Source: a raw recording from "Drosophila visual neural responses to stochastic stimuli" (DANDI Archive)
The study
The authors alter ion channel expression in single cell types of the fly's motion-detection circuit and ask how the timing of excitatory and inhibitory inputs relates to the speed tuning of the direction-selective T4 (light-edge) and T5 (dark-edge) cells. Mi1 and Tm3 excite T4; Mi4 and CT1 inhibit it.

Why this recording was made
It is one of many Mi1 recordings, from control flies and from flies with channel knockdown in Mi1. This is a control female (Mi1_GC6f, no manipulation listed). Two-photon imaging (930 nm) of the optic lobe of a living fly; Mi1 neurons carry GCaMP6f, brighter when calcium rises. One grey fluorescence panel. The clip covers 0 to 59.69 s in 195 frames, about 0.31 s apart, each averaging 4 raw frames (13 Hz assumed; a series header says 3 Hz), so faster changes are blurred. It is an excerpt from mid-recording (raw frames 5793-6572 of 11576). The session used visual stimuli, but what was shown during the clip is not stored. Horizontal stripes or uniform flicker are probably stray stimulus light. Frames appear already motion-corrected, with possible black margins or jumps; light smoothing, fixed contrast, no bleaching correction. Scale and orientation unknown; no structures are labelled. The clip was not chosen for its content and may be uneventful.

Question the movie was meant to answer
Does Mi1 calcium fluorescence change over the minute, and if so where, when and how strongly?

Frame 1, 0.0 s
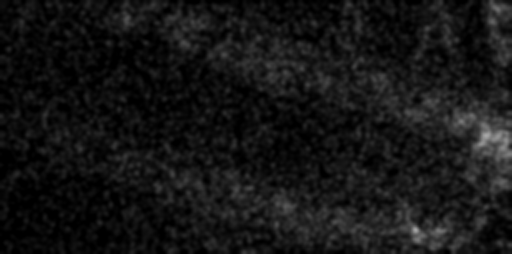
The system is a population of Mi1 neurons in the medulla of the fly's optic lobe. From other work, each visual column holds one Mi1, with arbors in layers M1 and M5 and a terminal in M9-M10, where it releases acetylcholine onto T4 dendrites (PMC5435463). When light increases, L1 releases less glutamate, which relieves inhibition of Mi1, although GABA receptors and parallel inputs also shape this response (PMC6845231). Mi1 depolarizes, voltage-gated calcium channels probably open, and GCaMP6f brightens. Mi1 calcium thus reports the timing of a fast excitatory input that T4 compares with Tm3, Mi4 and CT1 signals. Channel knockdown in other flies tests what sets that timing; this control supplies the normal reference.

Here the arbors of many neighbouring columns merge into two roughly parallel bands with a darker zone between them, probably two Mi1 layers such as M5 and M9-M10, though depth is unlabelled. Faint strands running toward the upper band may be the neurites linking it to more distal arbors. Most of the population is dim, consistent with low resting calcium, while both bands have brighter patches toward the same end. Those columns could be more active, express more indicator or simply lie better in focus; one frame cannot separate these, so the test is whether they change over time.

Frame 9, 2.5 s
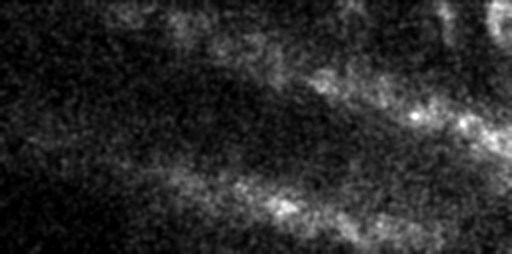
Mi1 neurons across many neighbouring columns probably raise their calcium together at the end of this interval. Both arbor bands and the strands above them brighten between 2.2 and 2.5 s, while the tissue-free region beyond the lower band stays equally dark, which argues against stray stimulus light. The zone between the bands lightens slightly in proportion, as expected if Mi1 axons or out-of-focus arbors lie there. A weaker shared brightening at 0.3 s had faded by 0.9 s, so the population is fluctuating rather than climbing steadily. A light increase that relieves L1 inhibition of many columns at once would explain this, with depolarization opening calcium channels in both layers of each cell, but the stimulus is unknown. The strands also change shape between frames, so a small focus shift could contribute to the rise.

The end of the upper band stays relatively bright even in dim frames, suggesting more indicator, better focus or higher resting calcium there. The lower band's end patch seen at 0.0 s is no longer its brightest part; its strongest spot is now in more central columns.

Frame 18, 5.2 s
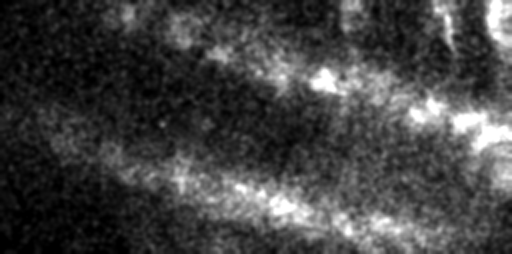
The Mi1 population loses its calcium signal and then climbs in steps to the strongest shared rise so far. Both arbor bands and the strands dim by 3.1 s, then brighten again and by 4.0 s already exceed their 2.5 s level. After a shallow dip at 4.3 s they climb through 4.9 s to a peak at 5.2 s, about three to four times the dim-state signal. The fall to 3.1 s, within about 0.6 s, fits channel closure and calcium clearance, as seen through GCaMP6f's own decay. A climb spread over about 2 s suggests repeated or sustained depolarization outpacing clearance. Light increments relieving L1 inhibition across many columns would explain it, but the stimulus is unrecorded, and shared brain-state changes remain possible.

The rise is largest in discrete clumps of the upper band, probably individual columns' arbors, some now at the display ceiling. Many of these clumps and the lower band's central spot recur in similar places, so the same columns probably combine strong responses with high indicator level or good focus. The strands still change shape, so movement in depth may contribute. Stray light is an unlikely cause, because the tissue-free region beyond the lower band hardly brightens.

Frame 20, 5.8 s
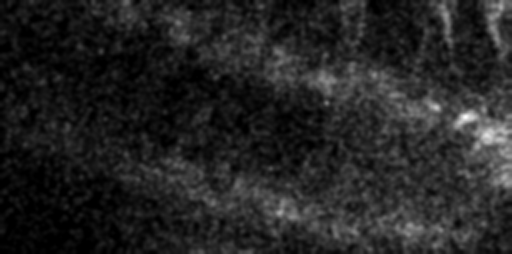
The Mi1 population ends its strong response within about 0.6 s, falling in two steps as both arbor bands and the distal strands dim at 5.5 s and again at 5.8 s. With no new rise, calcium is probably being pumped out and buffered faster than channels admit it, and GCaMP6f unbinding slows the visible decline. Light going off would allow L1 to inhibit Mi1 again. But Mi1 calcium also peaks and then sags under steady light in other recordings (PMC6845231), so the fall need not mark light offset.

The lower band's central clump and the upper band's discrete columns fade in place, which favours loss of calcium over sideways movement. At 5.5 s the upper band keeps about three quarters of its gain and the lower band about three fifths, even in parts that never reached the display ceiling. By 5.8 s the two are nearly equal, so one sample's difference, with focus changing, does not establish different kinetics between layers. The upper band's end columns again stay brightest in the dim state, supporting a higher baseline there. The thick distal profile thins to a strand as it dims, so a small focus change may still contribute.

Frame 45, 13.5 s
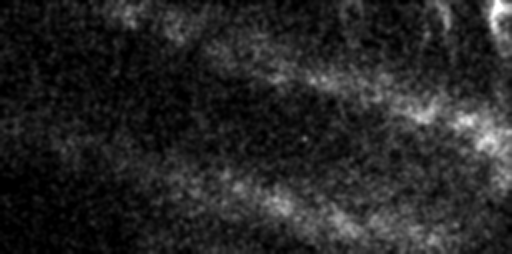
The Mi1 population gives two small, brief pulses and then settles into a higher, fluctuating level. Both arbor bands stay low through 7.4 s, brighten modestly at 7.7-8.3 s, return to a low near 9 s, brighten again at about 9.8 s and dim by 10.5 s. From 11.4 s they rise and stay raised, reaching their highest level of the interval at 12.6-13.2 s and remaining above the earlier low at 13.5 s. The bands change together, as expected if depolarization opens calcium channels in both layers of the same cells. The move from brief pulses to a sustained rise suggests that excitatory drive strengthened near 11.4 s. Brighter or more frequent light increments are a plausible but unrecorded cause.

The upper band's end columns also dim strongly by 7.1 s, so their brightness is not only a fixed baseline, though they remain relatively bright.

The distal strands do not follow one common course: the straight one is brightest in the small pulses near 8.3 and 9.8 s, while its neighbour brightens and opens into a loop from 12.6 s. Columns may differ in activity, but the changing shapes make a focus shift a likely contributor.

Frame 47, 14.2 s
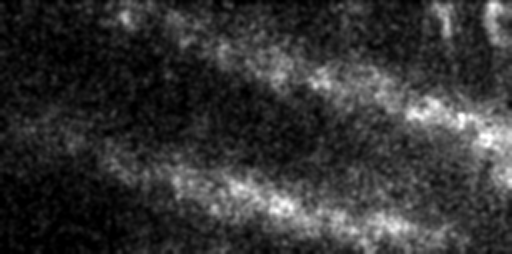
The Mi1 population adds a further calcium rise to the one under way at 13.5 s, most of it within the last 0.3 s. Both arbor bands change little overall by 13.8 s, then brighten together by 14.2 s while the zone between them remains comparatively dark. A new depolarization across many columns, opening calcium channels faster than pumps clear the calcium, would produce this step; a light increment is a plausible trigger, but the stimulus is unrecorded.

The lower band gains clearly in its central columns, where the recurrent clump and a neighbour brighten in place and the signal extends into dimmer columns beyond. The upper band also rises over much of its length, but its brightest columns approach the display ceiling, so the layers' gains cannot be compared fairly.

Both distal strands brighten with the bands in the final step, which fits shared calcium entry. The straight one gains more, whereas the looped one had dimmed at 13.8 s and ends below its 13.5 s level. Calcium and a small focus shift probably combine in these thin profiles.

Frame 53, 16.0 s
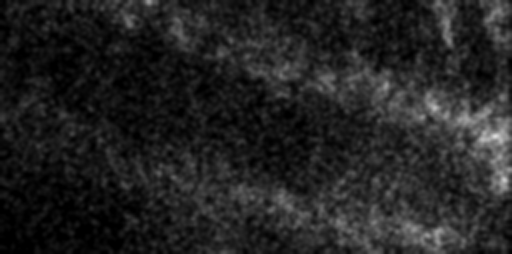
The Mi1 population lets its calcium fall, gives one brief shared pulse, then loses it again and is still dimming at 16.0 s. Both arbor bands stay high until 14.5 s, dim by 14.8 s, rise sharply at 15.4 s to their highest level since 5.2 s, and lose that gain by 15.7 s. Such a short pulse fits a transient depolarization, with channels closing and calcium cleared within a few hundred milliseconds, near the limit set by GCaMP6f decay and this sampling. A light increment could trigger it, but the stimulus is unrecorded. The distal strands brighten with both bands at 15.4 s, as expected if all parts of these cells share the calcium rise.

By 16.0 s both bands are well below the pulse but not yet at their lowest, and the lower band has faded more than the upper. Its central columns have nearly disappeared, while a patch nearer its brighter end stands out and the upper band's clumps look rearranged. Calcium loss alone should dim columns in place, so tissue movement or a focus shift probably exaggerates this final drop.

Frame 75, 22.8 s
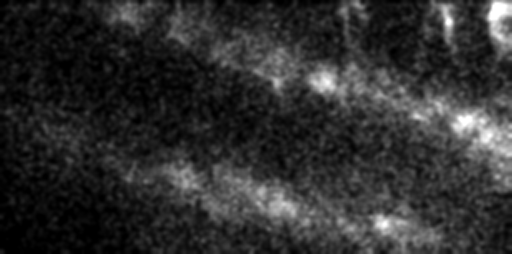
The Mi1 population stays in a mostly low-calcium state for several seconds, then mounts a strong shared response between 21.5 and 22.8 s. From 16.3 to 21.5 s, both arbor bands are mostly dim and the lower band almost disappears, so excitatory drive was probably weak. Small rises at 17.8, 18.8 and 20.9 s show that it was not absent.

At 17.8-19.1 s the straight distal strand and a compact clump of the upper band are bright while the loop and lower band stay dim. A shift in depth, bringing one column's neurite and arbor into focus, is the likelier reading, although selective activation of that column is possible. The loop is back by 20.9 s, when both bands brighten modestly, so that small rise is more likely calcium.

The bands step up slightly at 21.8 s, and by 22.8 s they brighten across many columns, most of the gain coming in the last 0.3 s. The zone between them stays much darker, as expected if depolarization reopens calcium channels in both layers. A light increment could release these columns from L1 inhibition, but the stimulus is unrecorded. Discrete arbor clumps brighten most, including the lower band's central columns.

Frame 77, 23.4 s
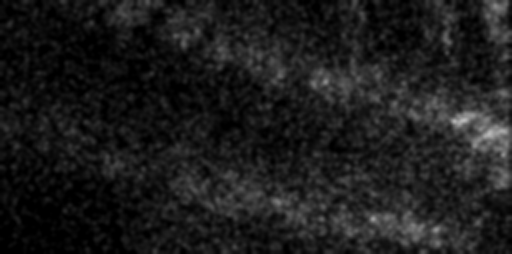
The Mi1 population ends its response almost as soon as it appears, losing most of the extra calcium signal by 23.1 s and more by 23.4 s. Both arbor bands dim across many columns, as expected if depolarization has ended, calcium channels have closed, and clearance is unopposed. A drop this steep is near the speed limit of GCaMP6f decay, so little calcium entry probably persisted after 22.8 s. As with the fall after 5.2 s, light going off or a transient response to sustained light would both fit.

The columns toward the brighter end of each band keep the most signal, while the lower band's central clump nearly merges with its neighbours, again suggesting higher baseline calcium or more indicator at that end.

The looped distal strand dims at 23.1 s while keeping part of its outline, which favours calcium loss. By 23.4 s it is diffuse, and the upper band's end clumps have become streaks, so a small tissue or focus shift probably exaggerates the later decline.

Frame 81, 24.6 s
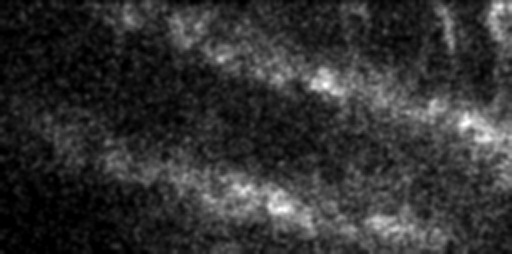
The Mi1 population recovers from its drop at 23.4 s and mounts another shared calcium rise, less than 2 s after the peak at 22.8 s. A modest gain at 23.7 s in both arbor bands goes no further through 24.0-24.3 s, then most columns brighten between 24.3 and 24.6 s while the zone between the bands stays much darker. Such a late, steep step fits renewed depolarization admitting calcium faster than it is cleared. A light increment relieving L1 inhibition could cause it, but the stimulus is unrecorded.

The lower band's central columns sharpen by 24.3 s, before the upper band clearly gains. This probably reflects focus or uneven column activity, and is too small to establish a lag between layers.

The recurrent clumps return in familiar places, and the upper band's end streaks become clumps again, supporting a brief tissue shift at 23.4 s. The neighbouring straight strand and end loop also sharpen, so better focus probably adds to the calcium rise.

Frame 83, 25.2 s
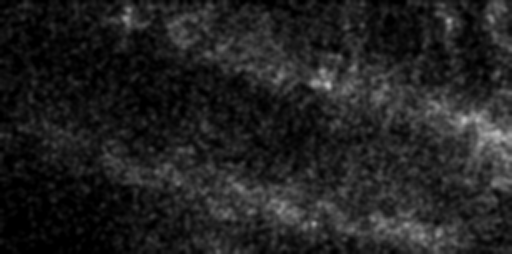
The Mi1 population ends this response within about 0.6 s, much as it did after the peaks at 5.2 and 22.8 s. Both arbor bands lose some signal by 24.9 s and considerably more by 25.2 s, as expected if depolarization has ended and pumps clear calcium with little new entry. Two shared rises less than 2 s apart, each followed by a rapid fall, fit brief, repeated drive better than sustained calcium entry, whether from light or brain state.

The lower band's central columns fade early, while the upper band's recurrent mid-band clump stays bright at 24.9 s and dims later. Because that clump was near the display ceiling, the lag does not show slower clearance in its layer.

By 25.2 s the upper band's end clumps are streaky again and the straight distal strand shrinks to a spot, so tissue movement probably exaggerates the second step. A small spot at the band's opposite end stays bright, perhaps through better focus.

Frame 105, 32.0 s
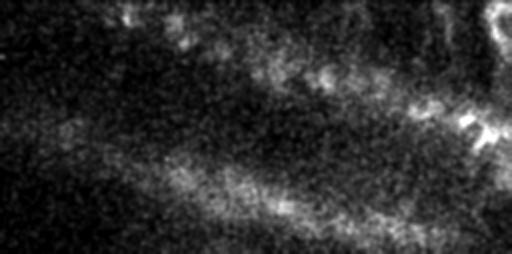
The Mi1 population gives a third closely spaced pulse, then is probably displaced from its usual imaging plane, and ends with a strong shared rise. Both arbor bands brighten steeply from 25.5 to 26.2 s, with the lower band's central columns and the end loop included, so repeated depolarization probably continued after 25.2 s. The pulse is mostly gone by 26.8 s.

From about 26.5 to 30.5 s the straight distal strand is thick and bright while the end loop is faint, and a compact arbor clump stands out below it, perhaps from the same column. Different neurites are therefore probably in focus, and black alignment margins in several of these frames support tissue movement. Selective activity in that column is possible. Within this view, the clump and both bands brighten by 27.4 s and fade by 28.6 s, which fits a small calcium pulse.

The loop regains its usual dominance over the strand by 31.4 s while both bands are still dim. They then rise through 31.7 s and brighten widely at 32.0 s, with the familiar end clumps and the lower band's central columns. Because the plane had largely returned beforehand, renewed depolarization is the likelier main cause.

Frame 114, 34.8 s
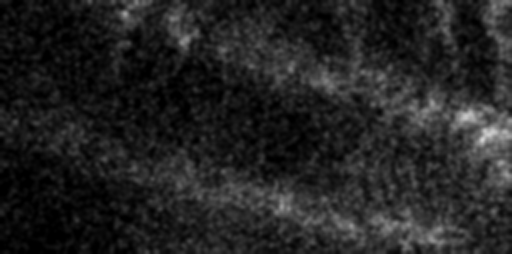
The Mi1 population extends its shared calcium rise to a peak at 32.6 s, fires up a second peak of similar size at 33.5 s, and then loses the signal in stages. At 32.6 s both arbor bands brighten beyond their 32.0 s level, most clearly in the lower band's central columns and the middle of the upper band. Because the end loop was already in view at 32.0 s, this further gain is more likely calcium than the returning plane.

The bands dim by 32.9 s to an intermediate level, then brighten again by 33.5 s. The upper band matches its first peak and the lower band falls somewhat short, with the strand and loop both bright. A second depolarization about 0.9 s after the first would produce this, whether from light or brain state. The bands then fall by 34.2 s, recover slightly at 34.5 s and fade further by 34.8 s, so the slow decline since 32.6 s reflects repeated calcium entry more than slow clearance.

The recurrent clumps mostly dim in place, favouring calcium loss, although the end arbor briefly becomes an arc at 33.2 s, suggesting some movement.

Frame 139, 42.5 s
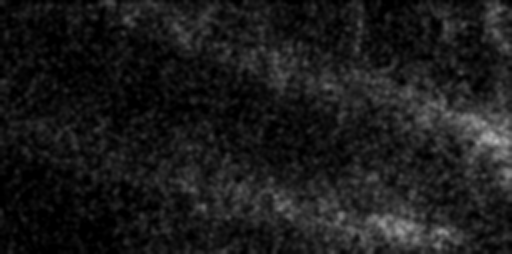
The Mi1 population settles into a low-calcium state for most of 7 s and mounts no strong shared response before 42.5 s. Both arbor bands lose more signal by 36.0 s and sink to one of their dimmest states at 38.2 s. They rise slightly at 39.1 s and more clearly in a brief shared pulse at 40.9 s, which is fading by 41.2 s. Excitatory drive was probably weak, with pumps holding calcium near rest, perhaps because light was steady, dim or absent. The short pulse shows that the columns could still respond together.

The loop remains at least as prominent as the straight strand throughout, unlike at 26.5-30.5 s, so displacement is unlikely to explain this low. The upper band's end columns stay brightest, again consistent with higher resting calcium, more indicator or better focus there. By 42.5 s the lower band's end patch stands out over faint central columns and a different distal strand appears, so a slight focus change may add to that uneven pattern.

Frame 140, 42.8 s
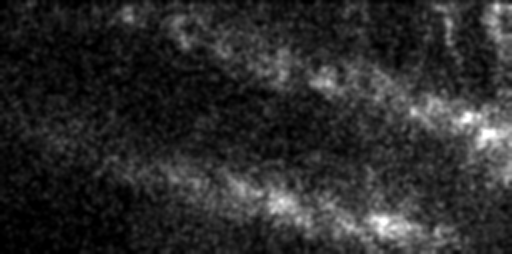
The Mi1 population mounts its first strong shared calcium rise since 33.5 s, and does so within a single 0.3 s step. Both arbor bands brighten across many columns while the zone between them stays much darker, as expected if depolarization opens calcium channels in both layers. A light increment ending L1 inhibition could drive this, but the stimulus is unrecorded.

The lower band gains most clearly: its central clump goes from faint to bright, its end patch strengthens, and the signal extends into dimmer columns beyond. The upper band's mid-band clump and end columns also return as compact spots.

The familiar straight strand and end loop both brighten with the bands, and their balance barely changes, which suggests much the same plane and favours calcium entry. The different distal strand seen at 42.5 s fades, so a slight focus change may still sharpen the clumps.

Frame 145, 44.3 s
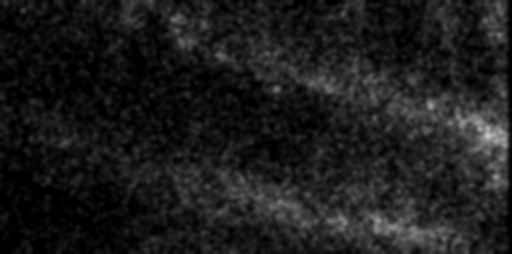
The Mi1 population holds its calcium rise for about 0.9 s after 42.8 s, then loses it within about 0.6 s. Both arbor bands brighten a little further by 43.1 s and remain high through 43.7 s. Continued calcium entry, opposed by clearance, could sustain this level, so the drive probably lasted longer than for the abrupt pulses at 5.2 and 22.8 s, whether from light or brain state. The final fall is fast, as expected once channels close and clearance goes unopposed.

The lower band starts to slip slightly earlier, its end patch by 43.4 s and its central columns by 43.7 s, while the upper band's mid-band and end clumps are still bright and compact. Some of those clumps touch the display ceiling and look sharpest at 43.7 s, so this small difference does not show different calcium handling in the two layers.

At 44.0 s both bands have dimmed clearly although the end loop and straight strand remain distinct, which favours real calcium loss. By 44.3 s the strands fade too and a black margin appears, so tissue movement probably exaggerates the last step.

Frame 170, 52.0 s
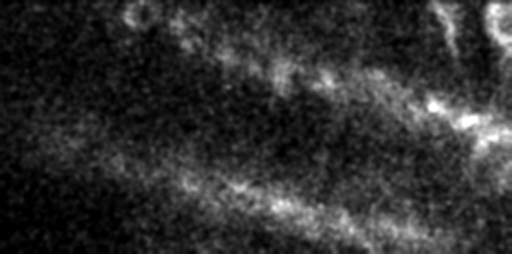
The Mi1 population stays mostly in a low-calcium state for about 6 s, then mounts another strong shared rise from 51.4 to 52.0 s. Both arbor bands recover modestly at 45.5 s. The upper band then fluctuates at a modest level until about 48.3 s while the lower band dims, and both are dim from 48.9 to 51.1 s, so drive was probably weak. Many columns then brighten in both bands over three samples, as expected if depolarization reopens calcium channels in both layers.

At 46.5-48.6 s one compact arbor clump and the straight strand are bright while the loop is mostly faint, much as after 26.5 s. This probably reflects a recurring displacement more than selective activation of one column. The loop regains its usual dominance by about 49 s, well before the bands rise, so refocusing is unlikely to be the main cause of the final rise.

Bouts of strong rises near 5, 14-15, 23-26, 32-34, 43 and 52 s recur about every 10 s. Two other control Mi1 recordings show the same period clearly and a third more weakly. A repeating stimulus is therefore the likeliest pacemaker, although its content is unrecorded. In other work, alternating 5 s light and dark flashes drive Mi1 on such a cycle (PMC6845231).

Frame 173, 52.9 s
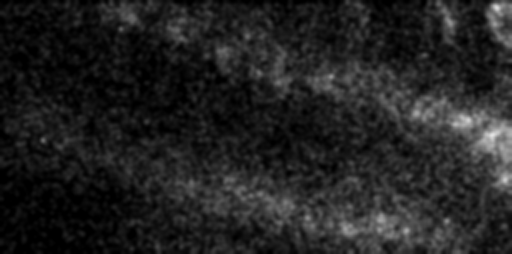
The Mi1 population ends this response within about 0.9 s of 52.0 s, holding most of its calcium signal through 52.3 s before losing it quickly. Both arbor bands then dim across many columns by 52.6 s and again by 52.9 s, as expected if depolarization has ended, calcium channels have closed and clearance goes unopposed. The brief hold resembles the one after 42.8 s, so drive probably outlasted the peak by a few hundred milliseconds, although near-ceiling clumps in the upper band could hide an early fall there.

The upper band's end clumps fade roughly in place through 52.6 s, and the loop keeps its outline at 52.9 s while the straight strand and both bands dim. That favours calcium loss over a wholesale change of plane. By 52.9 s, however, one of those clumps has spread into a diffuse patch, so slight movement probably adds to the last step. Columns toward the brighter end of both bands again retain the most signal.

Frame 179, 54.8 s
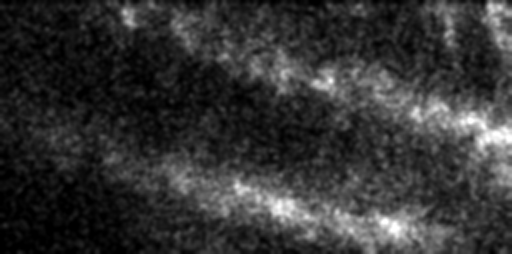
The Mi1 population finishes clearing calcium and then mounts a second strong shared rise, about 2.8 s after the peak at 52.0 s. Both arbor bands fade to one of their dimmest states by 53.8 s, recover slightly at 54.2 s, then brighten steeply through 54.5 and 54.8 s. This gradual-to-steep climb fits renewed depolarization that increasingly outpaces clearance. A light increment could drive it, but the stimulus is unrecorded.

The lower band's end patch stands out slightly at 54.2 s, and its central columns follow, spreading into neighbours by 54.8 s. The early lead is too small to show that activity travels between columns. The zone between the bands is much fainter but lightens in proportion to them, while the tissue-free region beyond the lower band stays dark, so that signal probably comes from Mi1 axons or out-of-focus arbors rather than stray light.

The distal strands fade and return with both bands while keeping much the same balance, which favours calcium over a change of plane. This closely spaced pair, like that at 22.8 and 24.6 s, means each roughly 10 s bout can contain several separate pulses.

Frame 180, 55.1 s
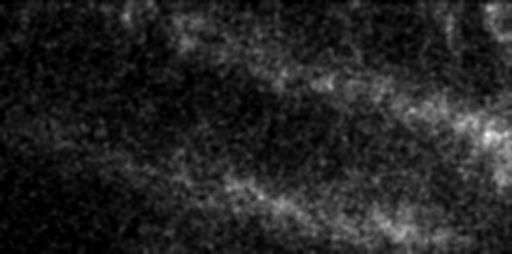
The Mi1 population ends this second response of the pair within a single 0.3 s step, with no hold like the one after 52.0 s. Both arbor bands dim across many columns, so depolarization has probably stopped and pumps are clearing calcium with little new entry. The drive behind this pulse was therefore probably brief, whether a short light increment or a transient response to longer light; the stimulus is unrecorded.

The lower band's central clump and end patch, and the upper band's mid-band clump, fade nearly in place, while the straight strand and end loop keep their outlines. That favours calcium loss over a change of plane more clearly than at 25.2 s, when the strand shrank and the clumps streaked. The end columns of the upper band again retain the most signal.

The slight lightening between the bands fades with them, which fits Mi1 axons or out-of-focus arbors. Stray stimulus light is an unlikely source, because the tissue-free region beyond the lower band changes little.

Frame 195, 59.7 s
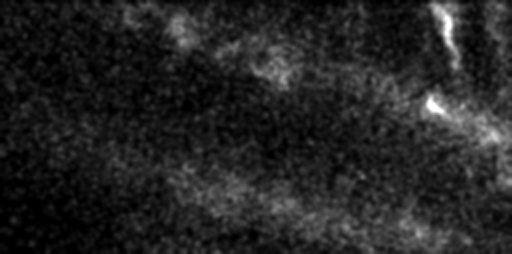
The Mi1 population mounts a third shared calcium rise by 56.0 s, nearly as strong as the one at 43.1 s, then probably slips into the displaced plane seen after 26.5 and 46.5 s. Both arbor bands brighten at 56.0 s with the familiar loop still in view, which fits renewed depolarization. By 56.6 s the straight strand and the compact clump below it become very bright while the loop and lower band fade, so one column's neurite and arbor have probably come into focus. Selective activation of that column is possible, but the loss of the loop makes it less likely.

Within this view, the strand and clump dim together at 59.1 s and recover by 59.4 s, when the bands also gain. This fits a small calcium pulse, though focus could contribute.

Mi1 fluorescence therefore changes repeatedly across many columns in both bands, in bouts about 10 s apart. The displaced view tends to recur in the dimmer part of that cycle. The bands still follow the cycle when displaced moments are set aside, and other Mi1 recordings share it, so a repeating stimulus is the likelier source of the rhythm, with movement perhaps accompanying it.

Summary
Mi1 neurons carry light-increment signals through the medulla to T4. In other work, brighter light relieves L1's glutamatergic inhibition, with GABA receptors and parallel inputs also contributing (PMC6845231). Mi1 depolarizes, calcium enters, and GCaMP6f brightens until calcium is cleared. Here many neighbouring columns, seen as two arbor bands that are probably different Mi1 layers, repeatedly gained and lost calcium together. Strong rises came in bouts: a climb to 5.2 s; 14.2-14.5 and 15.4 s; 22.8, 24.6 and 26.2 s; 32.6 and 33.5 s; 42.8-43.7 s; and 52.0, 54.8 and 56.0 s. Between them the population was mostly dim, notably at 6-11, 16-21, 35-42 and 45-51 s, with small pulses such as the one at 40.9 s. The bouts recur about every 10 s. Two other control Mi1 recordings show this period clearly and a third more weakly, so a repeating stimulus probably paces it, although its content is unknown. The end columns of the upper band usually stayed brightest. A probably displaced plane, with a bright straight strand and compact clump, recurred at 17.8-19.1, 26.5-30.5, 46.5-48.6 and from 56.6 s. There was no lasting upward or downward trend.

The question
Yes: Mi1 fluorescence changes clearly and repeatedly. Above the dark background and relative to their dim state, strong rises added roughly one to two times that signal across a band. The 5.2 s peak added about two and a half to three times, a lower limit because many clumps reached the display ceiling. Proportional gains were largest in the upper band's mid-band clump and the lower band's central clump, and smaller in the already bright end columns. Both bands rose and fell together, and the zone between them followed in proportion, probably through axons and out-of-focus arbors. The tissue-free region stayed nearly dark, so stray light is not the main cause. The fall from 54.8 to 55.1 s, with strands keeping their outlines, is among the best evidence that calcium itself changes. At 59.7 s one strand and clump are bright over modest bands, showing how displacement can mimic local activity. Neither stimulus tuning nor layer delays can be judged.

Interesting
First, bouts are paced at about 10 s, yet each holds a different number and shape of pulses: one abrupt peak, a 0.9 s hold, or two or three peaks. Alternating 5 s light and dark flashes drive Mi1 calcium to a peak and then a plateau in other work (PMC6845231). A similar slow cycle with faster changes inside it would fit, but that is a guess. I am fairly confident of the period and not of the stimulus. Aligning faster recordings to the stimulus log would test it.

Second, columns toward one end of the upper band stayed brighter in most low states, while gaining proportionally less. This could mean a gradient in resting calcium, or more indicator, out-of-focus background or better focus. My confidence in a calcium difference is low. A co-expressed calcium-insensitive fluorophore, imaged through depth and across flies, would separate these.

Third, the displaced view tended to fall in the dim part of the 10 s cycle, though not at 35-42 s. Fly movement may follow changes in visual drive, or one column may be active out of step with its neighbours. Changed neurite outlines and alignment margins favour movement. I am fairly sure of the timing, less so of the cause. Recording behaviour with volumetric two-channel imaging, with and without stimuli, would test it.

